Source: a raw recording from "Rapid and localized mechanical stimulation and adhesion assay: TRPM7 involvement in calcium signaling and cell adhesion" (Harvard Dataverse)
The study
The authors vibrate a soft gel beside human umbilical vein endothelial cells (HUVECs) with a glass probe and follow intracellular calcium. One series varies the gel coating (full fibronectin, low fibronectin, none); another compares TRPM7 siRNA with non-targeting siRNA.

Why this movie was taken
It is one of many recordings in the coating series, made to compare calcium signals between substrates. Here the 20 kPa polyacrylamide gel had no crosslinker or fibronectin, and no siRNA was used. Left: DIC. Right: same field, YPet/ECFP ratio of the Cameleon calcium FRET sensor (higher = more calcium; log scale, blue <=1.5, cyan 2.0, green 2.7, yellow 3.7, red >=5). Brightness follows sensor fluorescence; colour in dim areas is unreliable. Widefield, 40x; pixel size not recorded (about 0.4 µm, inferred). 17 unevenly spaced frames at 0, 30, 60, 90, 120, 185, 191, 202, 213, 225, 237, 252, 266, 296, 326, 356, 386 s. The stimulus (about 207 Hz, probe nominally 6 µm from the cell edge) fell between frames 5 and 6, while imaging was paused; the vibration is not filmed and the probe position is not logged. Fluorescence was smoothed and background-subtracted per frame, without bleach or drift correction.

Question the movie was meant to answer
Does the calcium ratio in a cell on an untreated gel change after local vibration and, if so, when, where and by how much?

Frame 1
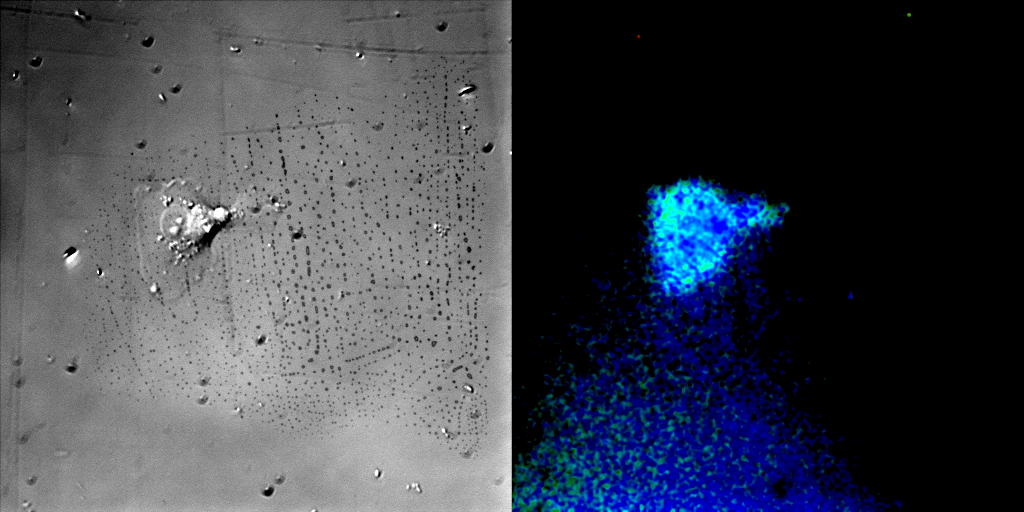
A single endothelial cell, with no neighbours in view to pass it signals, sits near rest before stimulation. Its cytosol carries Cameleon, in which calcium-loaded calmodulin folds onto a binding peptide and brings ECFP and YPet together, raising the ratio. Endothelial cells normally hold cytosolic calcium near 100 nM by pumping it out across the plasma membrane and into the ER. Force can raise it by opening mechanosensitive channels (TRPM7 is the study's candidate) or by triggering IP3-driven ER release. Vibration delivered through a gel should reach these pathways mainly via integrins bound to matrix, so a gel without crosslinker or fibronectin tests whether a poorly anchored cell still responds.

This cell has nonetheless spread: DIC shows a thin lamella around a rounded nucleus, a crowded granular centre and a tapering process. It probably clings through adsorbed serum proteins or matrix it secreted. The many granules could be vesicles or early stress.

The ratio is about 1.5 to 2 across most of the body, with no coherent calcium hotspot or wave. Slightly higher patches near the margins and lower values at the base of the process may reflect thickness and noise. The dim haze beyond the lamella is background, not cell calcium. One frame cannot establish a stable baseline.

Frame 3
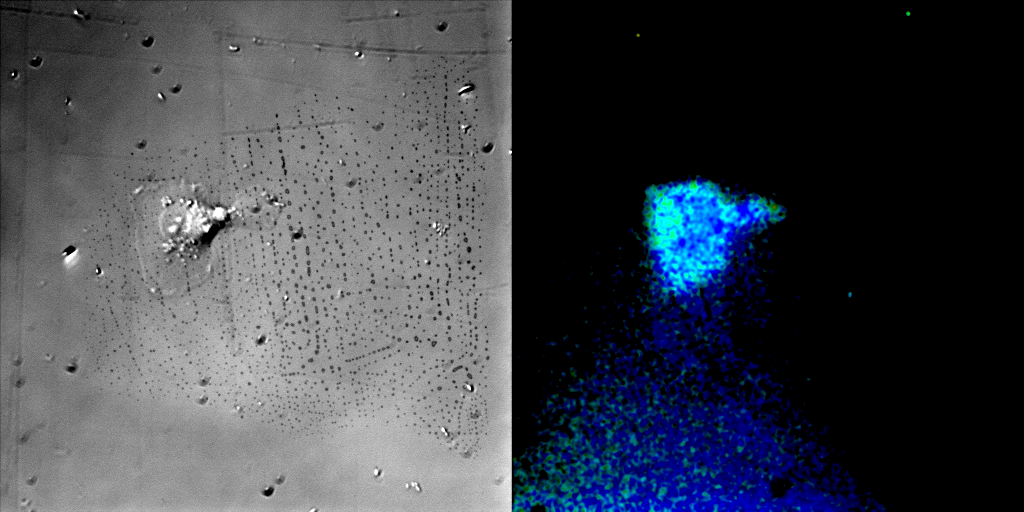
The cell is holding its calcium near rest, so pump-driven clearance appears to balance leak and entry before any vibration. Across the first three frames (about 60 s on the recording schedule, not the labelled 48 s), the ratio averages about 1.8 over the body and varies by only about 1%. No spike or wave crosses it, though frames 30 s apart could miss a brief one.

The ratio is repeatedly a little higher along the lamella margin opposite the process, where it edges up by about 4%, and lower at the base of the process. It could be a real standing calcium difference, but cell thickness, background subtraction or slight channel misalignment are as likely.

The membrane is busier than the calcium signal. A bright fold at the lamella corner farthest from the process widens into a short ridge at 30 s and has nearly gone by 60 s, probably an actin-driven ruffle. Granules shift around the nucleus. The sensor-filled part of the process ends slightly nearer the body, by roughly 2 µm at the inferred scale, so cytoplasm may be starting to draw back or thin there. The cell is therefore active but calcium-quiet.

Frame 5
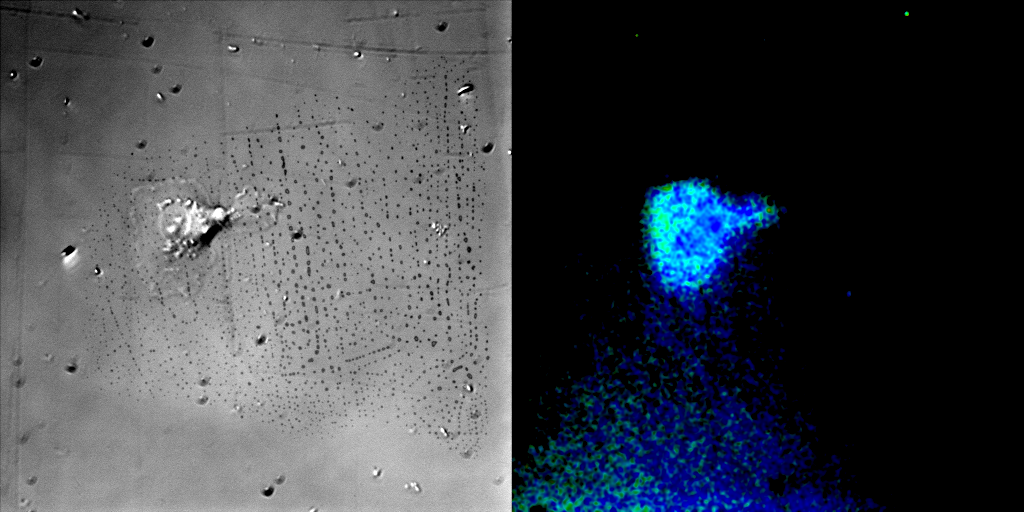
The cell reaches the end of its pre-stimulus baseline with calcium still near rest: by the recording schedule this is frame 5, at 120 s, the last before vibration. Cameleon averages about 1.8 over the body and varies by about 1% across all five frames, so clearance probably still balances leak and entry. The lamella side opposite the process is the exception: it has climbed slowly from about 1.84 to 1.95 since the first frame, while the process base stays lower. Because this gradient and its drift existed before stimulation, neither can later be counted as a response. The climb does not spread inward or build into a spike.

The membrane is more active than the calcium signal. A ridge on the free lamella margin beyond the granules at the middle time point (90 s) is fainter now, and by 120 s membrane folds sharpen around the process, probably actin-driven ruffling on weak adhesions. The sensor-filled process meanwhile ends about 3 to 4 µm (inferred scale) short of its first position, although the lamella margin opposite it has not pulled in. Cytoplasm is probably drawing back from, or thinning in, the process before any vibration and without a detectable cell-wide calcium rise.

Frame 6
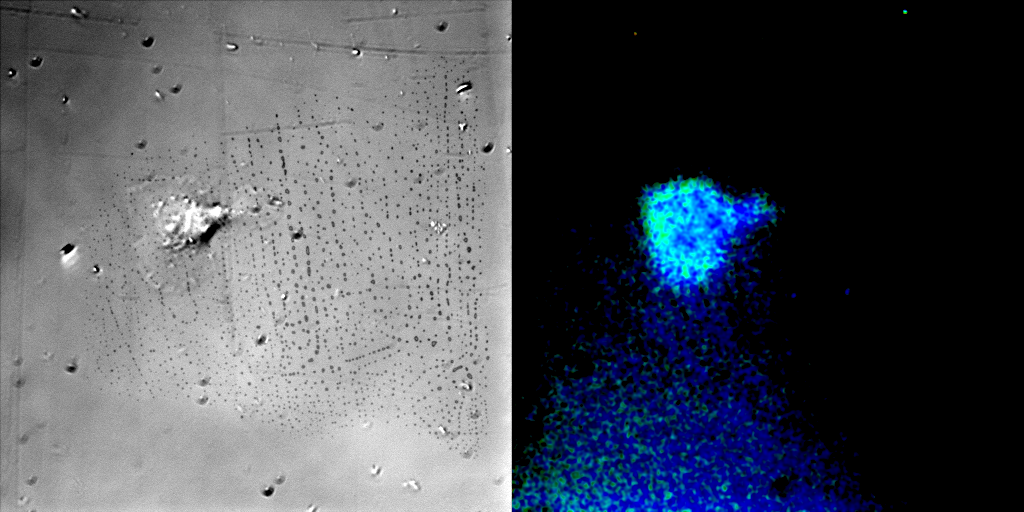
The cell emerges from vibration with calcium still near rest. This is frame 6, at 185 s on the recording schedule, the first after the stimulus and 65 s after the last baseline image. Cameleon averages about 1.81 over the body, the same as before, with the standing higher margin opposite the process and the lower process base. An isolated high patch at the process tip is gone, but in such a dim region that is within noise. In this group's method the pause is spent placing the probe, and imaging resumes immediately after the vibration is triggered (PMC3203865), so a large rise should still be under way here. Entry or IP3-driven release was probably too small to detect, or has yet to develop. Weak integrin coupling to the untreated gel could explain that, but this frame cannot test it.

The cell's appearance changed more. The granules now crowd towards and over the nucleus, whose outline is less distinct, and the lamella margin has faded. The marks on the gel are as sharp as before, so refocusing is an unlikely cause, although brighter transmitted light lowers all DIC contrast somewhat. Mild contraction or a change in cell height is possible. The main sensor footprint has barely changed, arguing against collapse of the lamella.

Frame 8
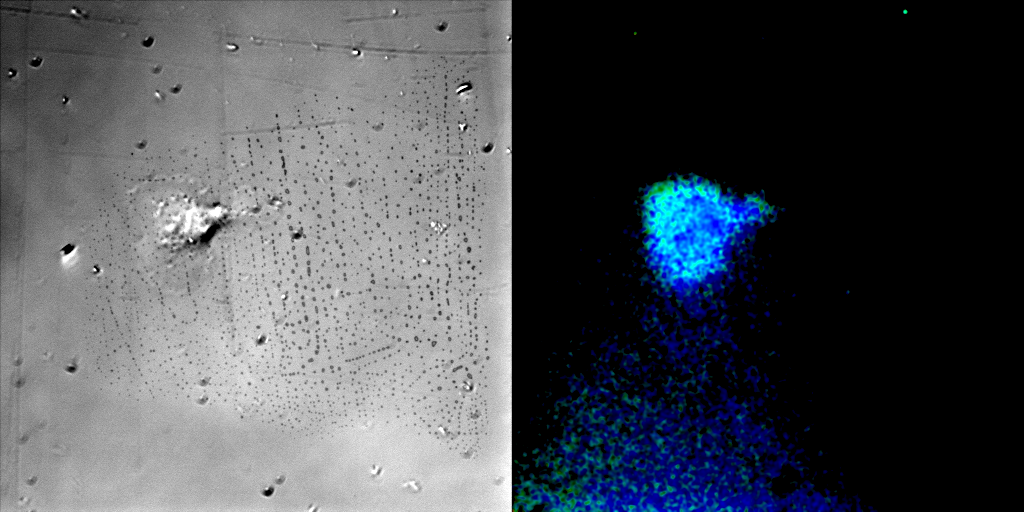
The cell still shows no coherent calcium response in the first three post-stimulus images (185, 191 and 202 s by the recording schedule, only 6 and 11 s apart). Cameleon averages 1.81, 1.78 and 1.78 over the body, neither climbing towards a delayed spike nor falling as if clearing a large one. Another cell on an uncoated gel in this series had roughly doubled its ratio in its first post-stimulus image, was as high 6 s later and was still about 16% up after another 10 s. A rise of that size would be plain here; only a much smaller or briefer one could have been missed.

The corner of the lamella farthest from the process reads up to about 17% above baseline at 202 s, and the process tip also looks slightly higher. Both are thin, dim edges, and the rise does not spread inward, so local calcium entry is a weak explanation.

The nucleus remains indistinct, and the sensor-filled process ends a further 2 µm or so (inferred scale) nearer the body. The membrane around it has faded in DIC although the gel beneath stays in focus, so slow withdrawal or thinning fits better than defocus. It comes without a detectable cell-wide calcium rise.

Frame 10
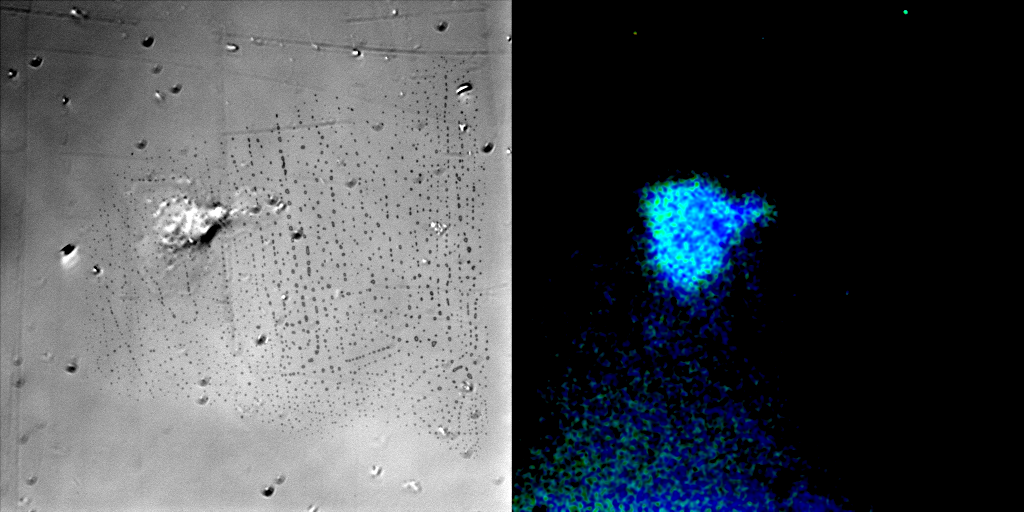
The cell still mounts no clear calcium response: across the frames at 202, 213 and 225 s on the recording schedule, pumping and buffering probably keep pace with any entry or ER release. Cameleon averages 1.78, 1.81 and 1.82 over the body, a rise of about 2% that only brings it back to, or just past, its pre-stimulus level. The side opposite the process recovers at 213 s but stays no higher than before vibration, then the lower body looks slightly higher at 225 s. These patches are near the flicker and do not travel as a coherent wave. Uneven bleaching or changing background could mimic so small a change.

The high corner at 202 s has largely faded, making sustained local entry there less likely. The process base remains lower, as before vibration.

The sensor-filled process scarcely shortens between these frames but keeps the loss it had built up since the start. The granules along it stand out a little more, probably from vesicle movement or membrane thinning around them.

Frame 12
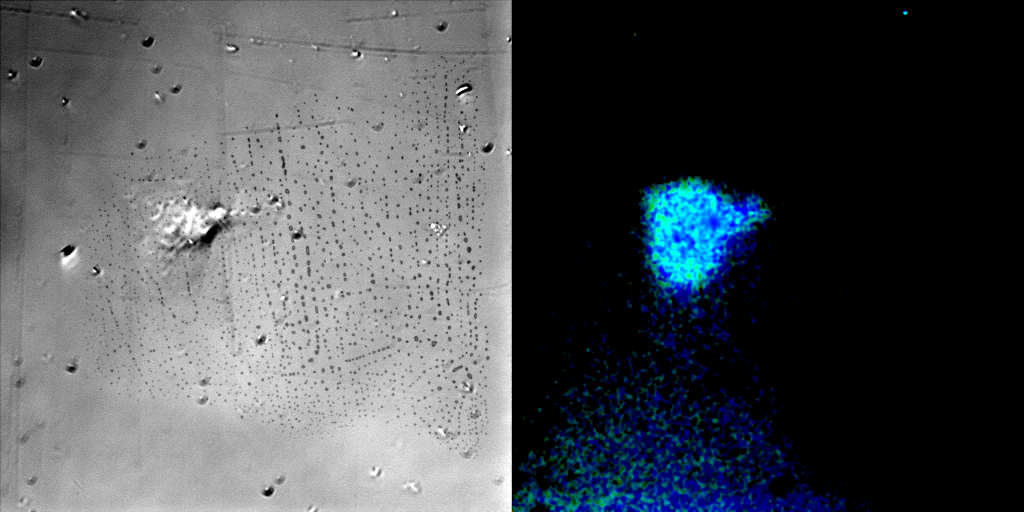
The cell may be letting its resting calcium creep up slightly, but it still produces no spike or wave. By the recording schedule these frames are at 225, 237 and 252 s. Cameleon averages 1.82, 1.81 and 1.84 over the body, so the last value is about 2% above the baseline mean. At first the side opposite the process reads highest; by 252 s values near 2 are spread more evenly along the lower and upper margins, with a low spot persisting near the process base.

The slight rise has no clear origin or travelling front, so a local channel burst or regenerative ER release is a poor fit. A small entry slightly outpacing the pumps is possible, probably as basal drift as much as a delayed mechanical response. Faster loss of ECFP than YPet signal, or changing background, could raise the ratio as much.

The granules keep rearranging across the former outline of the nucleus. The process has lost most of the membrane veil around it in DIC, and its sensor outline remains shortened, while the lamella edge opposite it holds its position at the same brightness. Cytoplasm withdrawing from, or thinning in, the process fits this better than general dimming.

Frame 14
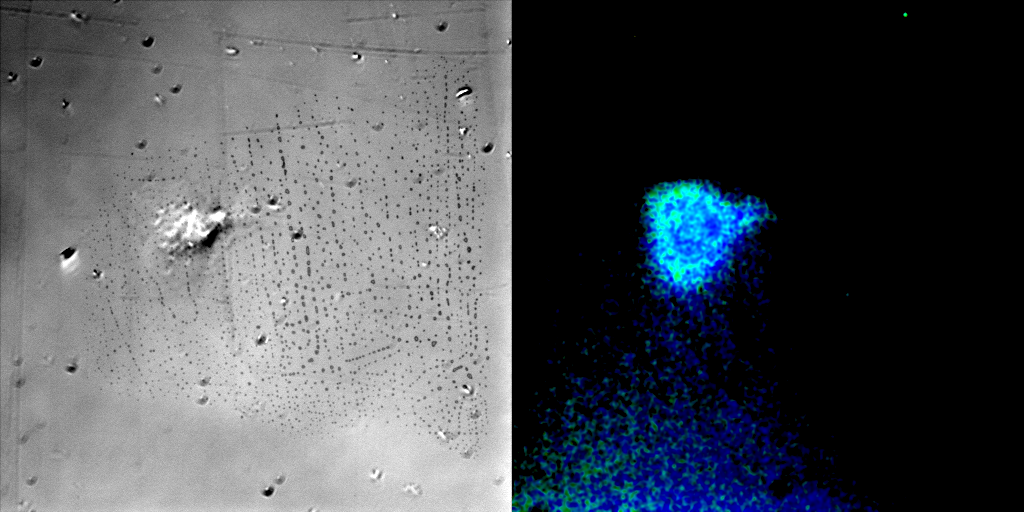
The cell does not build on the slight calcium rise at 252 s, nor does it wholly lose it. By the recording schedule these frames are at 252, 266 and 296 s, and Cameleon averages 1.84, 1.82 and 1.83 over the body, 1 to 2% above the pre-stimulus mean, with no spike or travelling front. A shift this small could be slow basal drift in calcium, but bleaching or background change would look the same.

By 296 s the centre is a little lower, and the clearest rise is along the upper lamella margin, which reads about 2.0 against 1.87 before vibration. Its corner farthest from the process briefly reads nearly 20% high at 266 s. The side opposite the process is no higher than in the baseline. Slow entry at the membrane could raise an edge, but this one is thin and dim, so sensitive to background subtraction, and the rise does not move inward.

In DIC the granular centre looks slightly more compact and the granules along the process fainter. Vesicle rearrangement or mild contraction is possible, but some marks on the gel also change slightly at 296 s, so a small focus change contributes. The shortened sensor outline of the process holds steady.

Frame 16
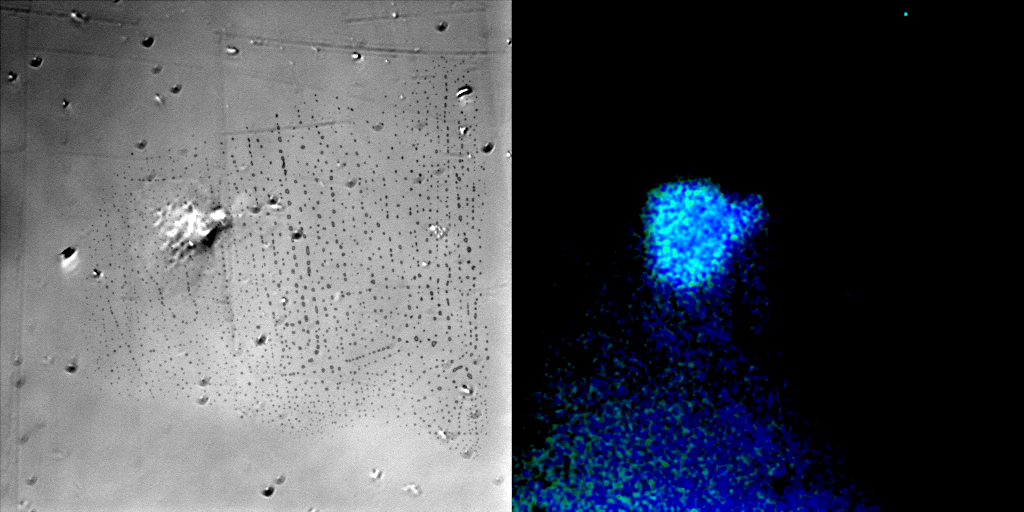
The cell stays near resting calcium almost three minutes after the first post-stimulus image, with no delayed spike or wave in the frames at 296, 326 and 356 s on the recording schedule. Cameleon averages 1.83, 1.82 and 1.79 over the body, so by 356 s it is back at its pre-stimulus level. At 326 s a small patch above 2 sits at the lower edge. By 356 s that patch is gone, the upper margin has dropped by about 8% since 296 s and the difference between margins and centre is weaker.

Sustained calcium entry along the membrane should have kept the margin high or raised the interior, so its fading weakens that idea. The background haze also reads slightly lower, so a shift in background subtraction may account for part of the change, although slight calcium clearance is possible.

The process reads lower at 356 s. Its sensor outline remains shortened, and the membrane around it is barely visible in DIC, although the granular debris at its former end stays in place on the gel. The cytoplasm therefore seems to have withdrawn or thinned there, and the low ratio in so dim a region is not good evidence of a local calcium fall.

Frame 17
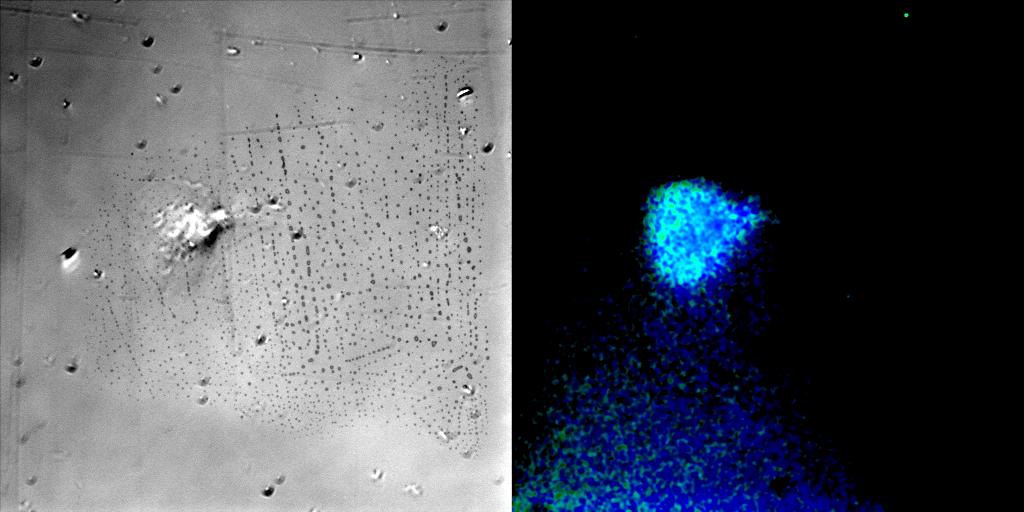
The cell ends the recording near resting calcium, with pumps and buffers probably still matching any leak or entry. Between 356 and 386 s on the recording schedule, Cameleon moves only from 1.79 to 1.83 over the body. The side opposite the process and the upper margin rise, but the centre rises by almost as much, while the region near the process base stays lower. A small change shared by the whole cell suggests drift or a background offset more than entry at one membrane.

The membrane is livelier: a folded ridge sharpens along the upper lamella, probably actin-driven ruffling, since the gel below the cell is equally sharp in both frames. The sensor-filled process does not regrow; it ends about 6 to 8 µm (inferred scale) short of where it began, and roughly half of that loss came before vibration.

Across the movie, the body never departs more than about 2% from its baseline mean, and the larger excursions, up to 19%, are brief and confined to a thin dim corner. Weak integrin coupling could explain the silence, but poor probe delivery, or a rise that ended within seconds, cannot be excluded, and one cell cannot isolate the coating's effect.

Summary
This isolated endothelial cell holds cytosolic calcium low by balancing leak and entry against pumping out of the cell and into the ER, and Cameleon reports that balance. In HUVECs on fully coated gels, vibration usually triggers entry through stretch-activated channels followed by IP3-driven ER release, and the full response needs actin and actomyosin tension (PMC3203865).

From 0 to 120 s (recording schedule; the last baseline frame is labelled 96 s), the body averages about 1.80, while the margin opposite the process drifts up from 1.84 to 1.95, the lamella ruffles and the sensor-filled process begins to shorten. The vibration fell in the unfilmed gap before 185 s. Afterwards granules crowd over the nucleus and the lamella outline fades, but calcium is as before. The body sits 1 to 2% above baseline from 252 to 326 s, returns to it at 356 s and reads slightly high again at 386 s. The main body keeps its footprint, but the labelled process ends about 6 to 8 µm (inferred scale) short of its start, with roughly half of that loss before vibration.

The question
The cell shows no clear calcium response after vibration, in any region, from 185 to 386 s. The body stays between 1.78 and 1.84, against 1.79 to 1.81 before, a difference too small to separate from bleaching and background. Only a thin, dim lamella corner and its adjoining upper margin exceed baseline flicker, by up to 19% and without spreading. The movie answers partly. Frames 1 to 5 (0 to 120 s) set the baseline; frames 6 to 8 (185, 191 and 202 s) show neither a spike nor a decaying tail, and frames 9 to 17 no wave or substantial delayed rise. Imaging resumes immediately after vibration in this method (PMC3203865), so a large transient is unlikely to have been missed, though the exact moment is not logged. Another uncoated cell in this series roughly doubled its ratio in its first post-stimulus image, and two others stayed flat. An uncoated gel therefore does not by itself prevent a response. Probe delivery here is unverified, and one cell cannot show that the missing coating is the reason.

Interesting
First, the cell is spread with a broad lamella despite the uncoated gel. It may attach through adsorbed proteins from its serum-containing medium or its own fibronectin. Spreading is clear; the cause is a guess. Fibronectin and paxillin staining, serum-free plating and integrin-blocking antibodies would test it.

Second, the process loses labelled cytoplasm and its membrane veil while the opposite lamella edge holds, and granules spread over the nucleus. The gel marks stay sharp across the pause, so refocusing does not explain most of this. Slow withdrawal on weak adhesions is likely, and as it began before vibration and comes without a calcium rise, it is not a clear response to force. Confidence is moderate, because thinning would look similar. A membrane marker, z-stacks and sham-vibrated cells would separate these.

Third, the margin opposite the process and the upper margin read higher than the centre, and the process base lower, before and after vibration. This is a slope across the cell, not a uniformly high rim. Steady local entry is possible, but uneven background, thickness or slight channel misalignment is likelier. Confidence that the pattern recurs is high; that it is calcium, low. A calcium-insensitive Cameleon, confocal imaging, and calcium chelation followed by ionophore calibration would test it.

